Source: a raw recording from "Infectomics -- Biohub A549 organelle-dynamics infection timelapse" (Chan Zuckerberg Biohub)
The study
An archive of live A549 human lung adenocarcinoma cells carrying fluorescent organelle reporters, imaged in 3D over time on the Mantis label-free and light-sheet microscope, either uninfected or infected with Zika or dengue virus. It was collected to follow organelles during infection. With this marker there are 12 uninfected, 6 Zika and 12 dengue fields.

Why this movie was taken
It is one of the dengue fields (MOI 5, well C2), not selected for what it shows; it may be uneventful. Top panel: fluorescence, green = G3BP1, a cytosolic protein that gathers in stress granules. Magenta is assigned to a viral sensor, but this well shows only background there, so nothing reports which cells are infected. Bottom panel: label-free phase of the same field, one plane. 22 frames, 27.8 min apart, from 5 h to 14.73 h after infection (taking the archive's hours post perturbation as the first frame); 0.190 µm per pixel. The fluorescence is a projection that may not span the cells' whole depth, shown at gamma 0.7 with fixed contrast; the brightest parts can saturate. Bleaching, drift and focus are uncorrected. Fields of one well can overlap.

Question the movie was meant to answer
Do the distribution and brightness of G3BP1, and the appearance of the cells, change over these hours after dengue virus is added, and if so when and in which cells?

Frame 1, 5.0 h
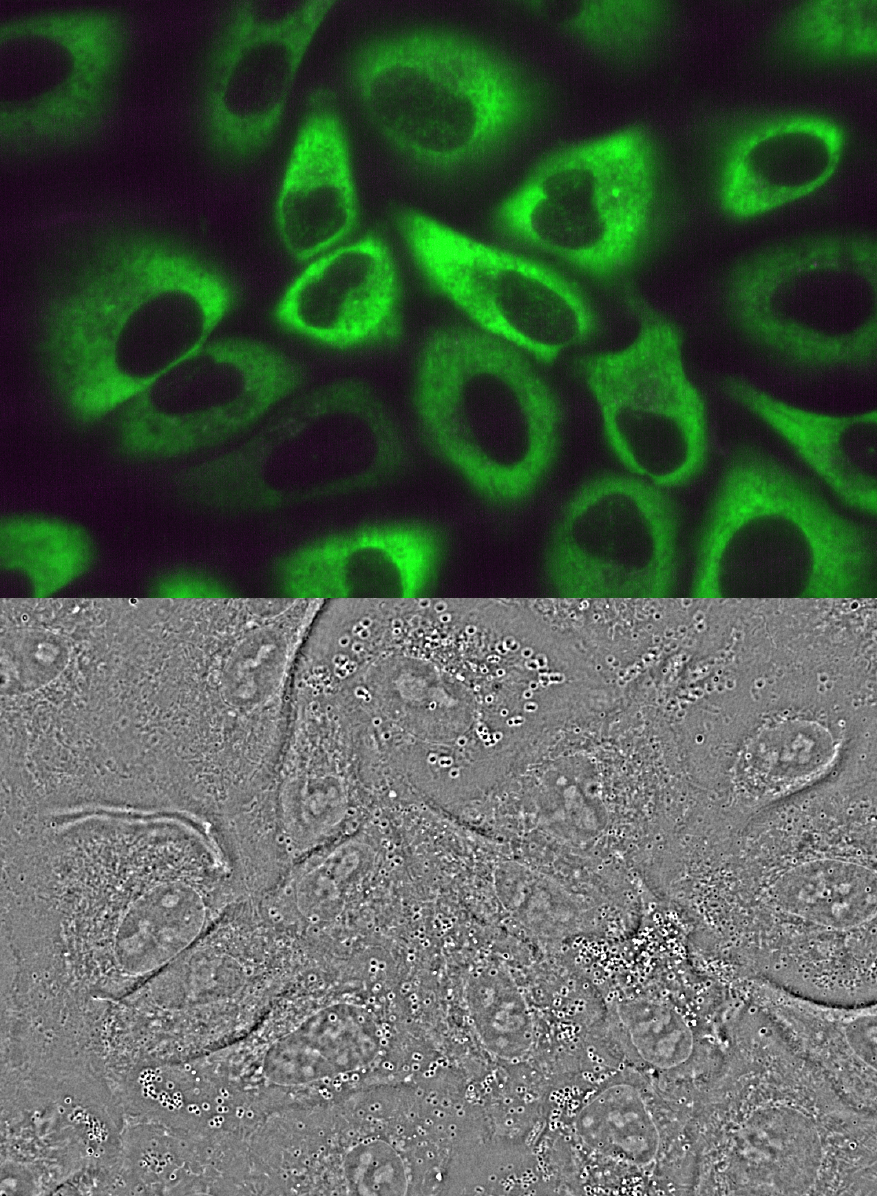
These A549 cells, from a lung adenocarcinoma with some alveolar type II traits, form a flat, living monolayer in which G3BP1 reports the state of cytoplasmic mRNA. Normally G3BP1 is dispersed in the cytosol. When stress halts translation initiation, often through eIF2α phosphorylation, ribosomes run off mRNAs and the exposed RNA helps G3BP1 condense into stress granules. Dengue virus could trigger this, since its RNA replicates on ER membranes through double-stranded intermediates that can activate PKR; in other work, however, flaviviruses often suppress granule assembly, and dengue RNA can bind G3BP1. The movie tests which response, if either, appears here, without showing which cells are infected.

At 5 h, when incoming genomes are probably just being translated and starting to replicate, the cells look unstressed. G3BP1 fills the cytoplasm almost evenly and is largely excluded from nuclei. Its level differs severalfold between neighbours, probably from uneven reporter expression. One cell with an indented nucleus holds a single compact G3BP1 spot, perhaps a small granule or an aggregate, too little to indicate a general stress response. In phase, cells are spread, with intact nuclear outlines and distinct nucleoli. Several contain clusters of refractile bodies, probably lipid droplets or lamellar-body-like vesicles, most densely packed beside one nucleus near the centre-right of the group.

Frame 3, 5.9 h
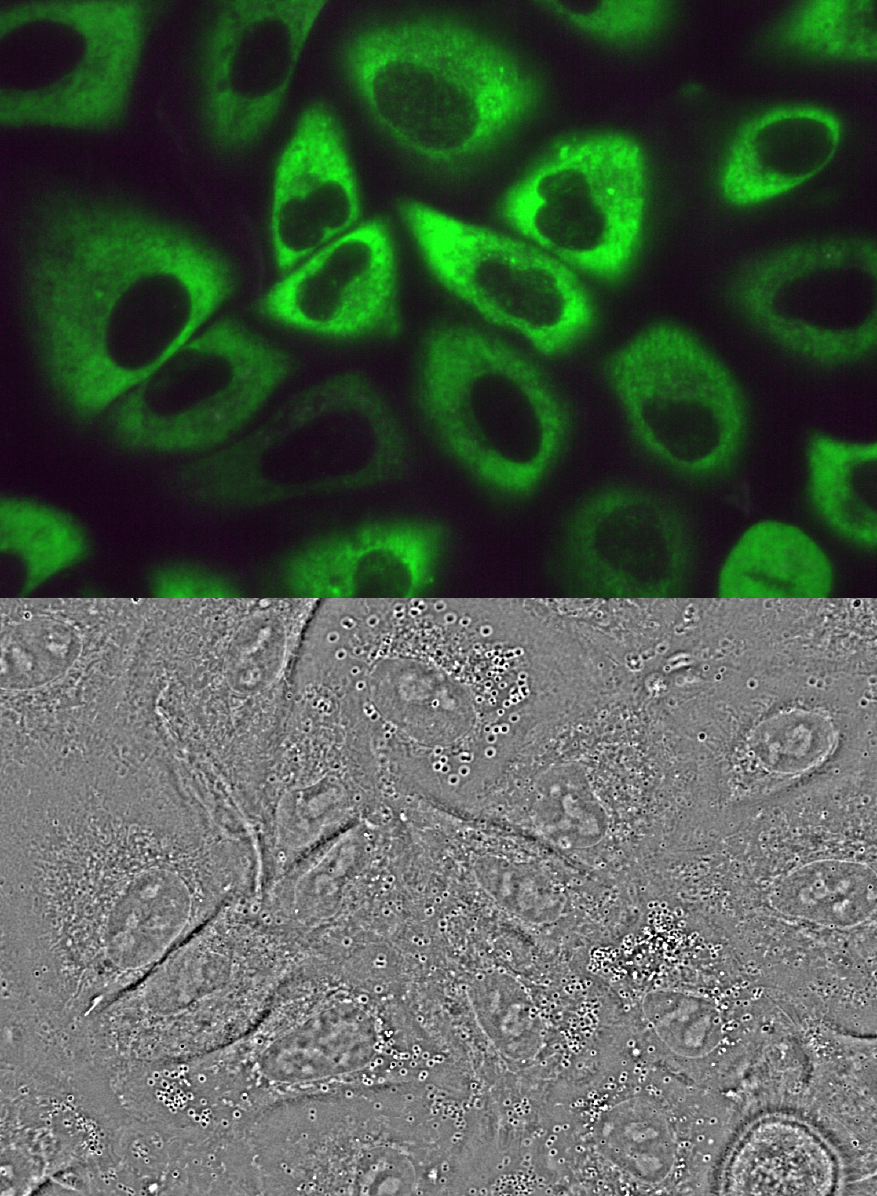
The cell at the lower right edge of the group has entered mitosis, so dengue exposure has not stopped this cell from dividing. At 5.5 h it was still spread, with a large nucleus excluding G3BP1. By 5.9 h it has rounded up, and G3BP1 fills it except for a thin central bar, almost certainly the chromosomes aligned in a metaphase plate seen edge-on. Its nuclear envelope therefore broke down within about 28 minutes, letting cytosolic G3BP1 mix into the former nuclear space, probably as CDK1 drove both envelope disassembly and loss of adhesion. This is redistribution by mitosis, not a stress response.

Elsewhere, G3BP1 remains largely dispersed. The single spot in the cell with the indented nucleus persists through all three time points, so it is a lasting body, but still cannot be identified as a stress granule. At 5.9 h that cell also carries a few bright bodies along its upper margin, more likely small blebs or ruffles holding cytosol than granules because they sit at the edge. The cell packed with refractile bodies retracted its extension and became oval, probably ordinary motility.

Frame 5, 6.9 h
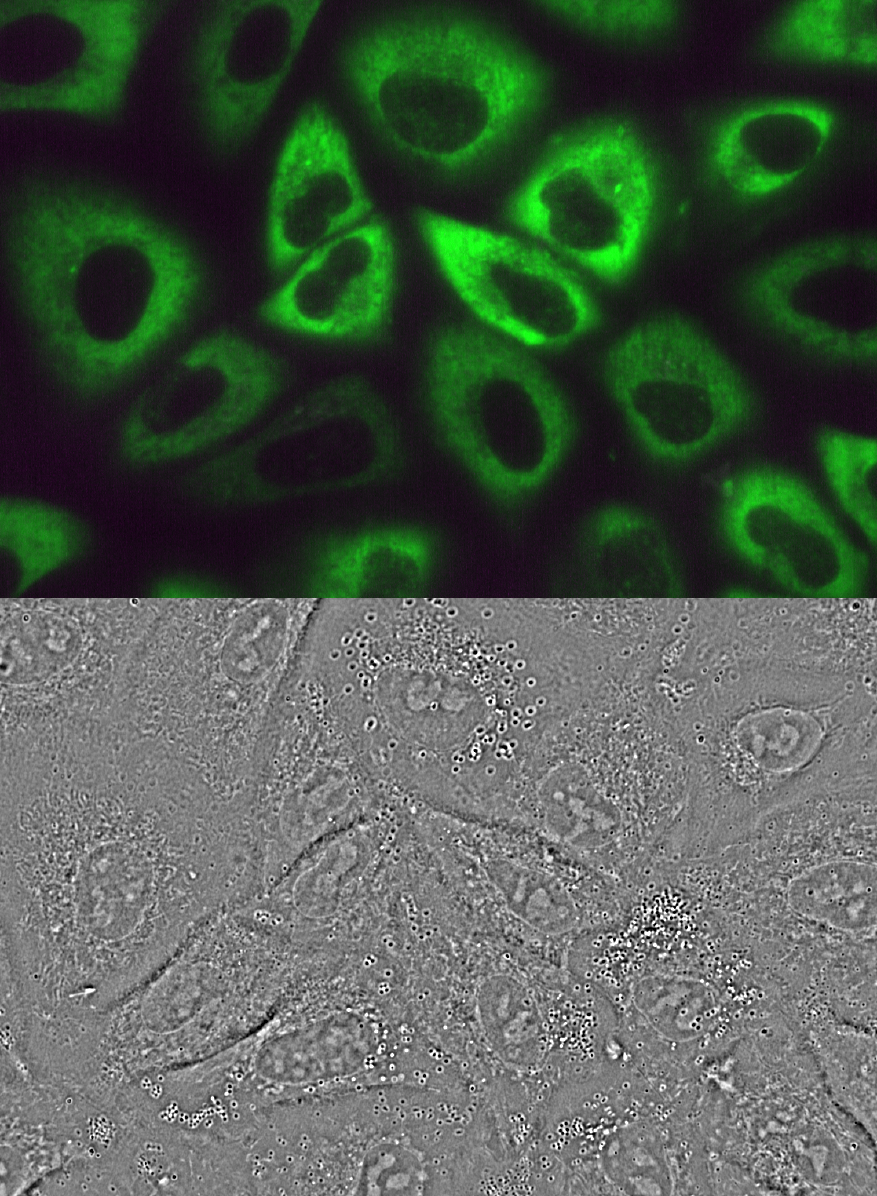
The dividing cell has left mitosis and rebuilt a working nucleus. By 6.4 h, one interval after metaphase, a nucleus again excluded G3BP1, so chromosome separation and envelope reassembly had occurred within about 28 minutes; anaphase itself fell between frames. By 6.9 h this daughter has spread and its nucleus is larger, probably through chromatin decondensation and renewed import. A G3BP1-filled edge beside it at the field border may be its sister, largely out of view.

At 6.4 h small G3BP1-containing beads ringed the daughter, outside its main body. They are probably blebs or swellings on retraction fibres holding ordinary cytosol, not stress granules. Nearly all are gone by 6.9 h, and the cell's re-spreading argues against apoptotic blebbing.

The other cells keep G3BP1 dispersed, and the spot beside the indented nucleus persists without new granules spreading through that cell. There is still no visible stress-granule response to dengue exposure. The slight overall dimming could be bleaching or focus, so it is not evidence of G3BP1 loss.

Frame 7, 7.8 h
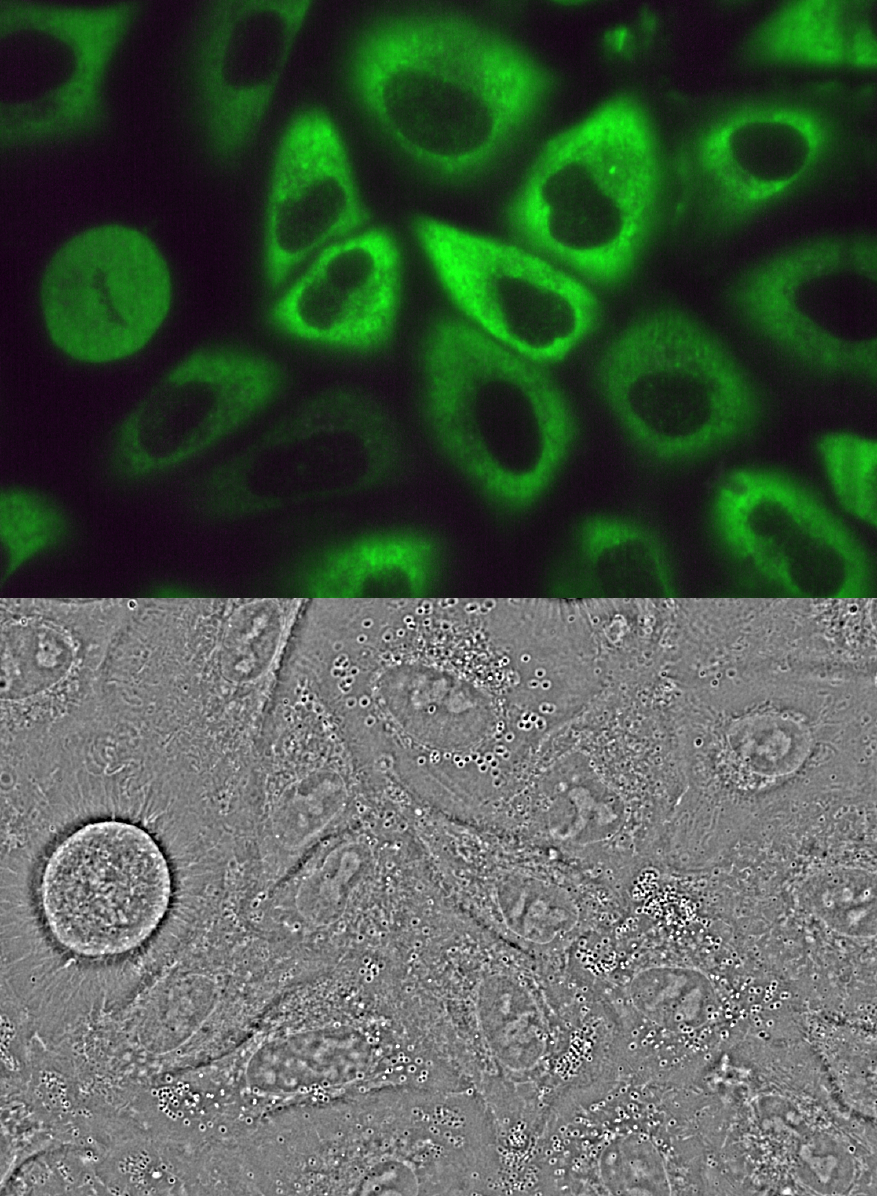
A second cell, the large spread one at the left of the group, has entered mitosis, so division continues nearly 8 h after dengue was added, although this cell's infection status is unknown. At 7.3 h it was still spread, with an intact, G3BP1-excluding nucleus. By 7.8 h it is a sphere about 24 µm across, and G3BP1 fills it evenly except for a narrow, ragged central bar, probably chromosomes at or near metaphase alignment. Nuclear envelope breakdown, rounding and most chromosome congression therefore fit within about 28 minutes. Fine radial fibres in phase are probably retraction fibres, which keep it anchored and can guide re-spreading.

At the upper border, a cell's G3BP1-filled edge has withdrawn, leaving bead-like remnants. It may also be rounding, but its body is out of view.

G3BP1 stays dispersed in the other cells, and the single spot beside the indented nucleus persists. There is still no visible stress-granule response.

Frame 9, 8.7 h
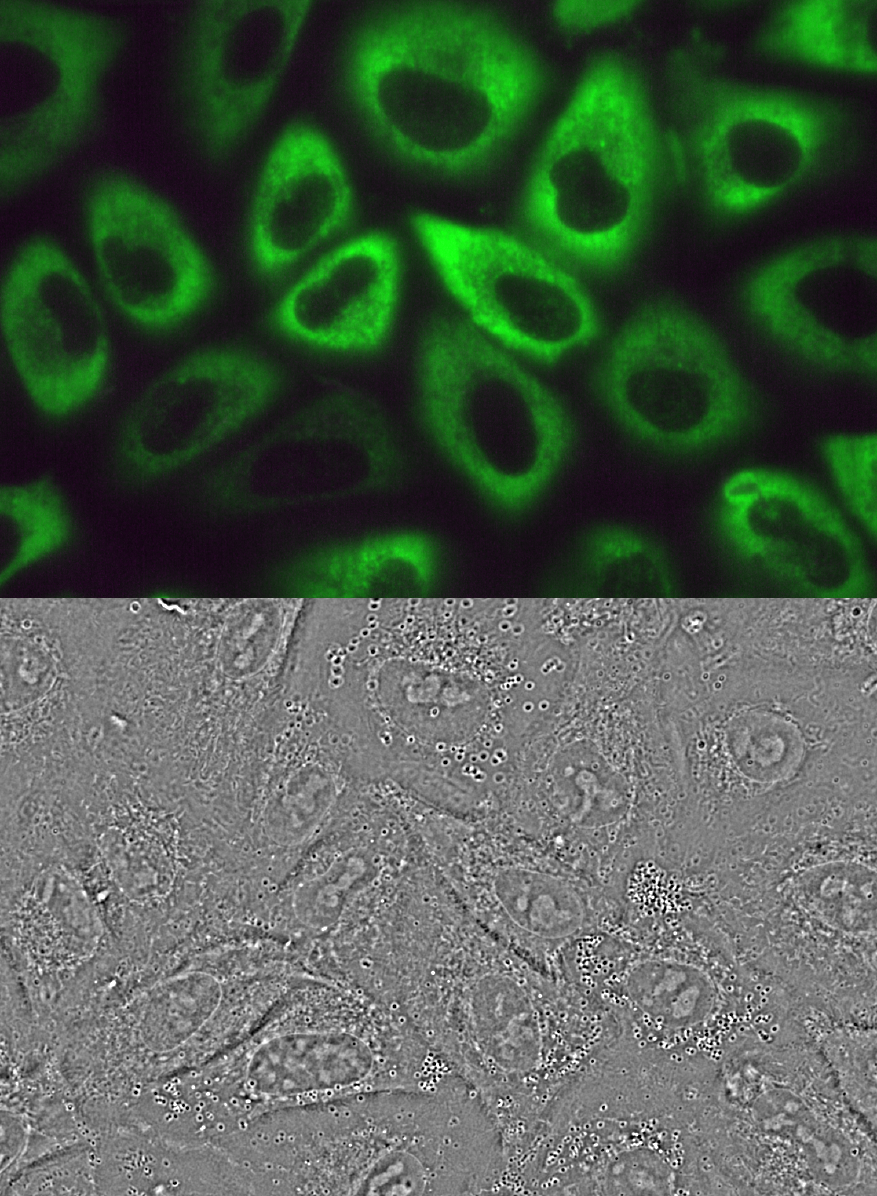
The large cell that was near metaphase at 7.8 h has completed division, with both daughters in view. By 8.2 h its chromosomes had separated, a furrow had split the cytoplasm, and two small, narrow nuclei already excluded most G3BP1; anaphase and furrowing fell between frames. The daughters were still compact, one of them thick in phase. By 8.7 h both have flattened and their nuclei are larger and rounder, probably through chromatin decondensation and nuclear import. Their mean G3BP1 levels differ by only about 10%, suggesting the cytoplasm was shared fairly evenly. This matches the first division's timing, so mitotic exit looks unimpaired here, though infection status remains unknown.

A G3BP1-filled edge has returned at the upper border, compatible with re-spreading after division, but its body is out of view. The lower-right cell now forms a G3BP1-lined loop at its margin, perhaps a ruffle or vacuole.

The spot beside the indented nucleus persists but is smaller than at 7.8 h, and no other granules join it. No stress-granule response is visible.

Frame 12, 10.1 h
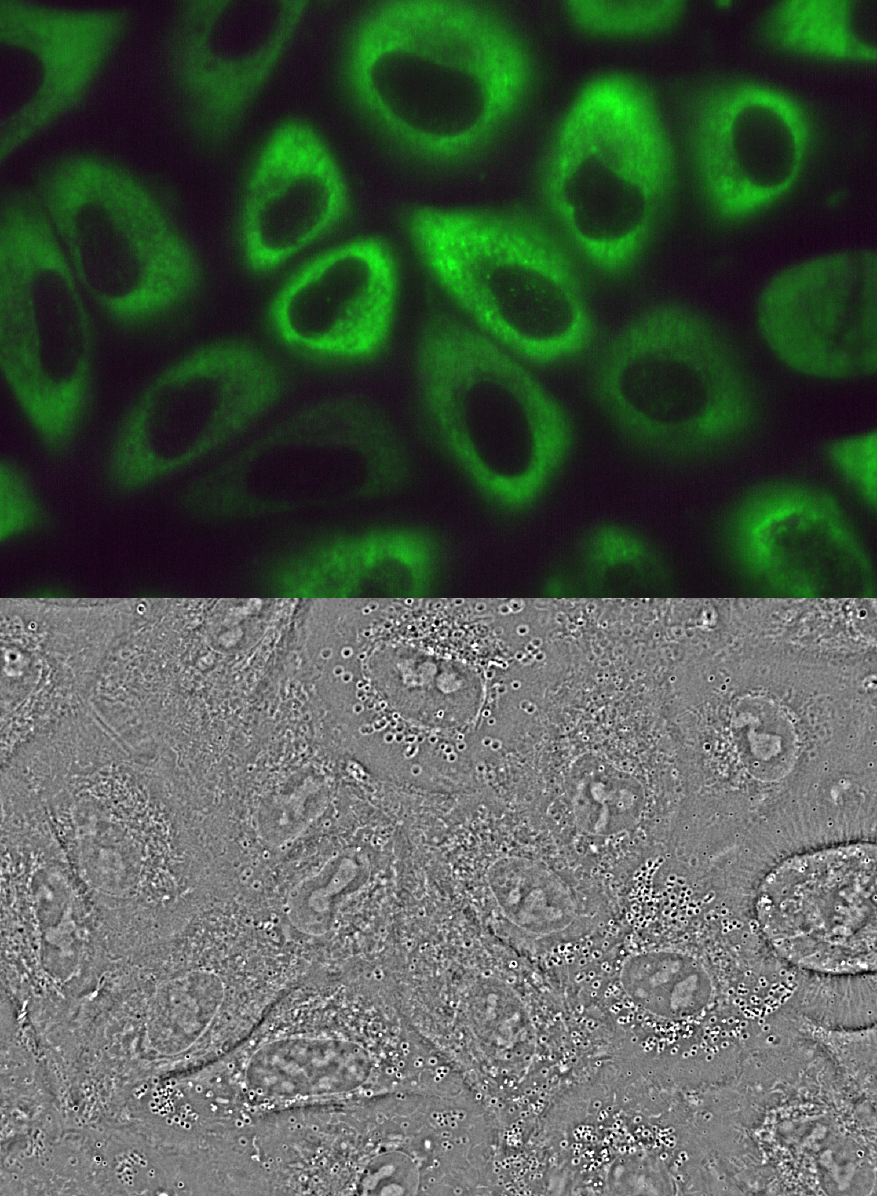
A third cell, at the right border, has entered mitosis about 10 h after dengue was added. Its nucleus still excluded G3BP1 at 9.6 h. By 10.1 h the cell is rounded and ringed by radial retraction fibres, and G3BP1 fills it almost evenly except for a dark bar, probably congressed chromosomes. As before, envelope breakdown and rounding fit within one interval. The second division's daughters continue to spread and now lie flank to flank; their dimmer G3BP1 probably reflects thinner cytoplasm.

In the bright tapered cell at the centre, G3BP1 is more granular at 9.6 and 10.1 h than at 9.2 h. These could be small condensates, but the cell also broadened, a focus change could expose existing texture, and fine puncta overlay its nucleus from the first frames, so this is not yet a stress-granule response.

The spot above the indented nucleus is still present at 9.2 and 9.6 h and faint at 10.1 h. The lower-right cell's marginal loop faded by 9.2 h, and by 9.6 h a G3BP1-poor pocket lay against its nucleus instead. The pocket may be the same structure moved inward, perhaps a vacuole or membrane fold, or a new one.

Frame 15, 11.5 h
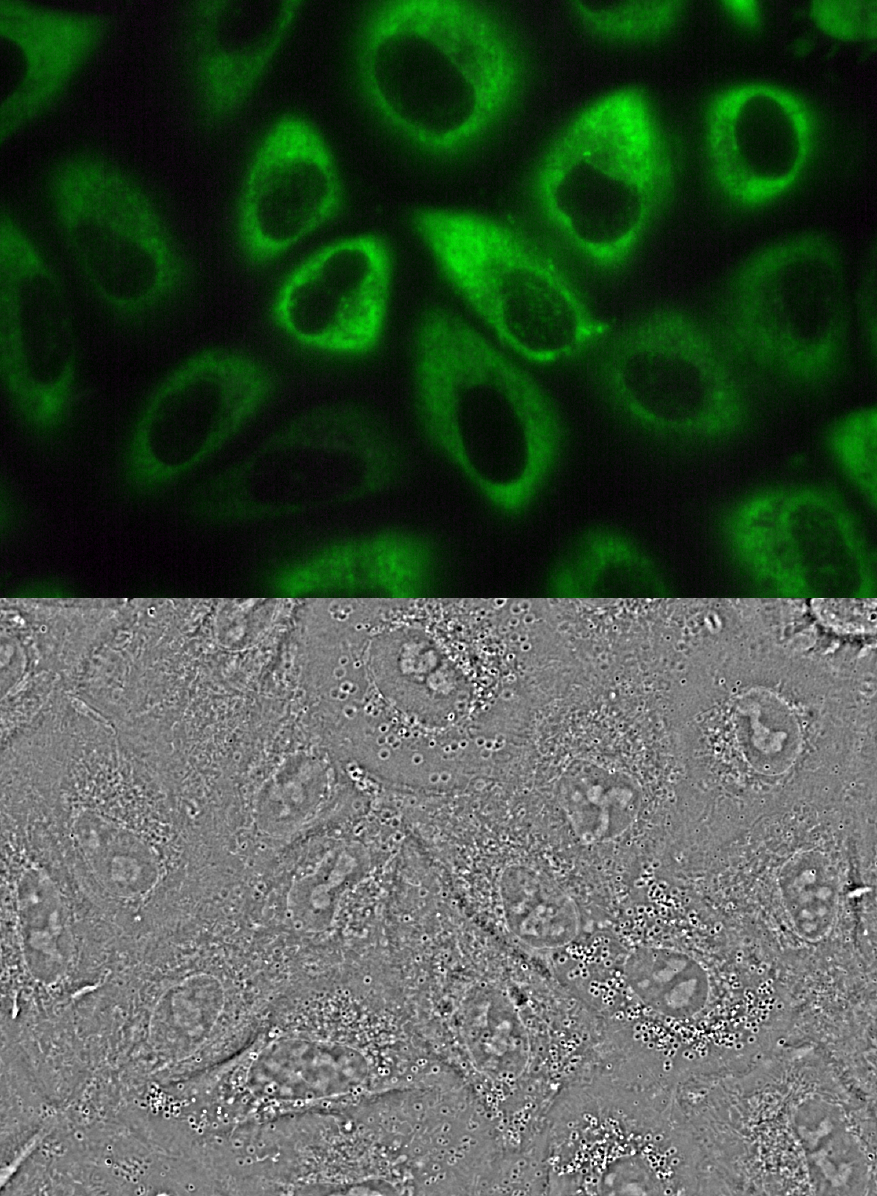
The third dividing cell has completed mitosis, about 10.6 h after dengue was added. By then it had become two daughters, one mostly out of view, and a compact, narrow nucleus already excluded G3BP1. The visible daughter flattened and its nucleus enlarged by 11.0 h, and by 11.5 h several nucleoli are distinct, indicating a return to interphase. A refractile body persists where the daughters meet, probably a midbody. Timing matches the earlier divisions. A fourth cell, in the upper right corner, has now rounded; G3BP1 fills its visible part and beads lie around it, suggesting mitosis, although no chromosomes are visible.

The tapered cell's coarse cytoplasmic granularity faded by 10.6 h, which argues against growing stress granules. Fine puncta remain over its nucleus, while new beads mark a small protrusion at its blunt end, probably cytosol in ruffles or membrane swellings. In the lower-right cell an angular, G3BP1-poor pocket stands out beside the nucleus at 11.0 h and persists at 11.5 h as fainter streaks, perhaps a vacuole or fold. No general stress-granule response is visible.

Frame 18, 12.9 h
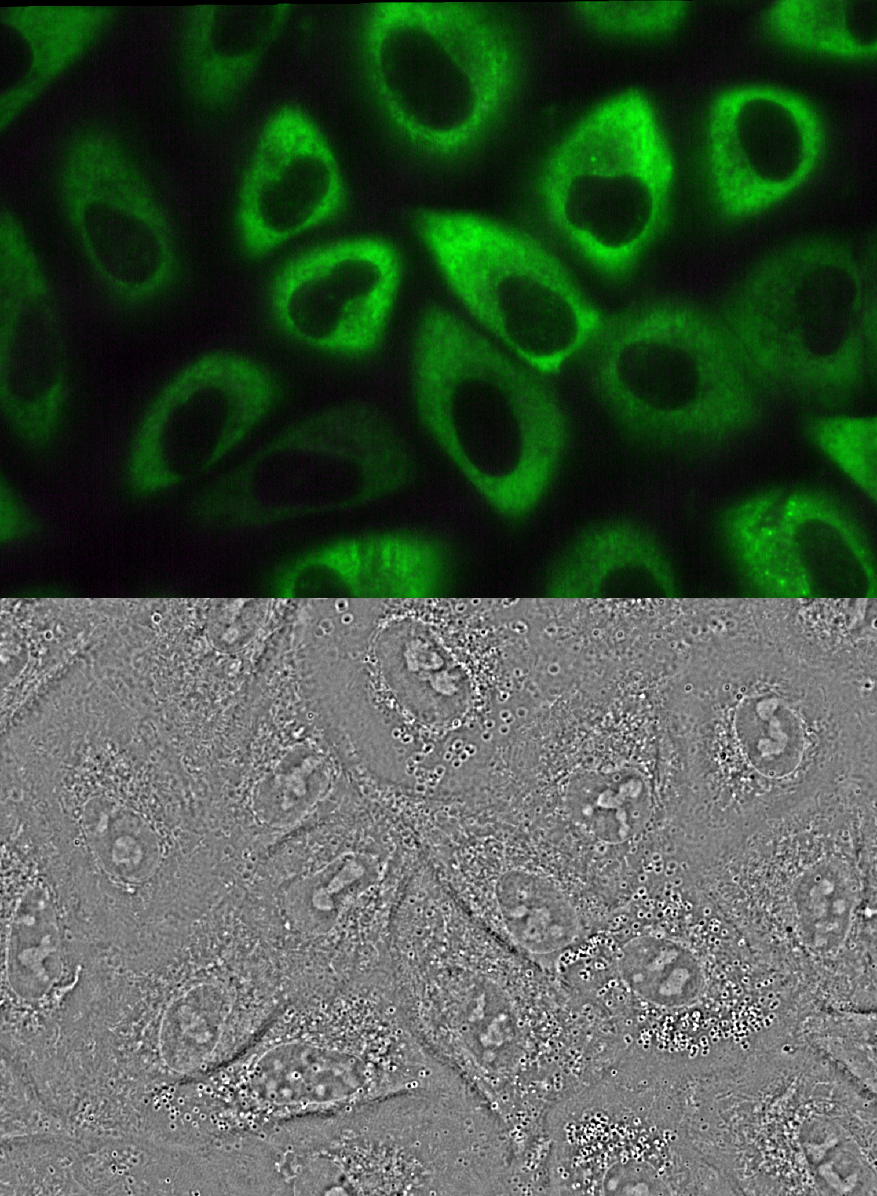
The lower-right cell, a daughter of the first division, has begun gathering G3BP1 into discrete puncta, the strongest candidate stress-granule response so far. Its cytosol was still largely smooth at 11.9 h; within one interval, by 12.4 h, fine puncta were scattered through it, and by 12.9 h several are compact and bright around G3BP1-poor streaks beside the nucleus. Translational arrest could have released mRNA for G3BP1 to condense, perhaps after PKR sensed replicating dengue RNA. However, its infection status is unknown, and the streaks continue the earlier pocket or fold, so aggregates or cytosol crowded between vacuoles remain possible. The cell stays spread with clear nucleoli, so it is neither dividing nor visibly dying.

Focus alone is an unlikely cause, because other cells stay smooth: the tapered cell has lost most puncta over its nucleus and its beaded protrusion has become a smooth edge. The spot by the indented nucleus persists. The fourth rounded cell has re-spread and shows a G3BP1-excluding nucleus, supporting completed mitosis.

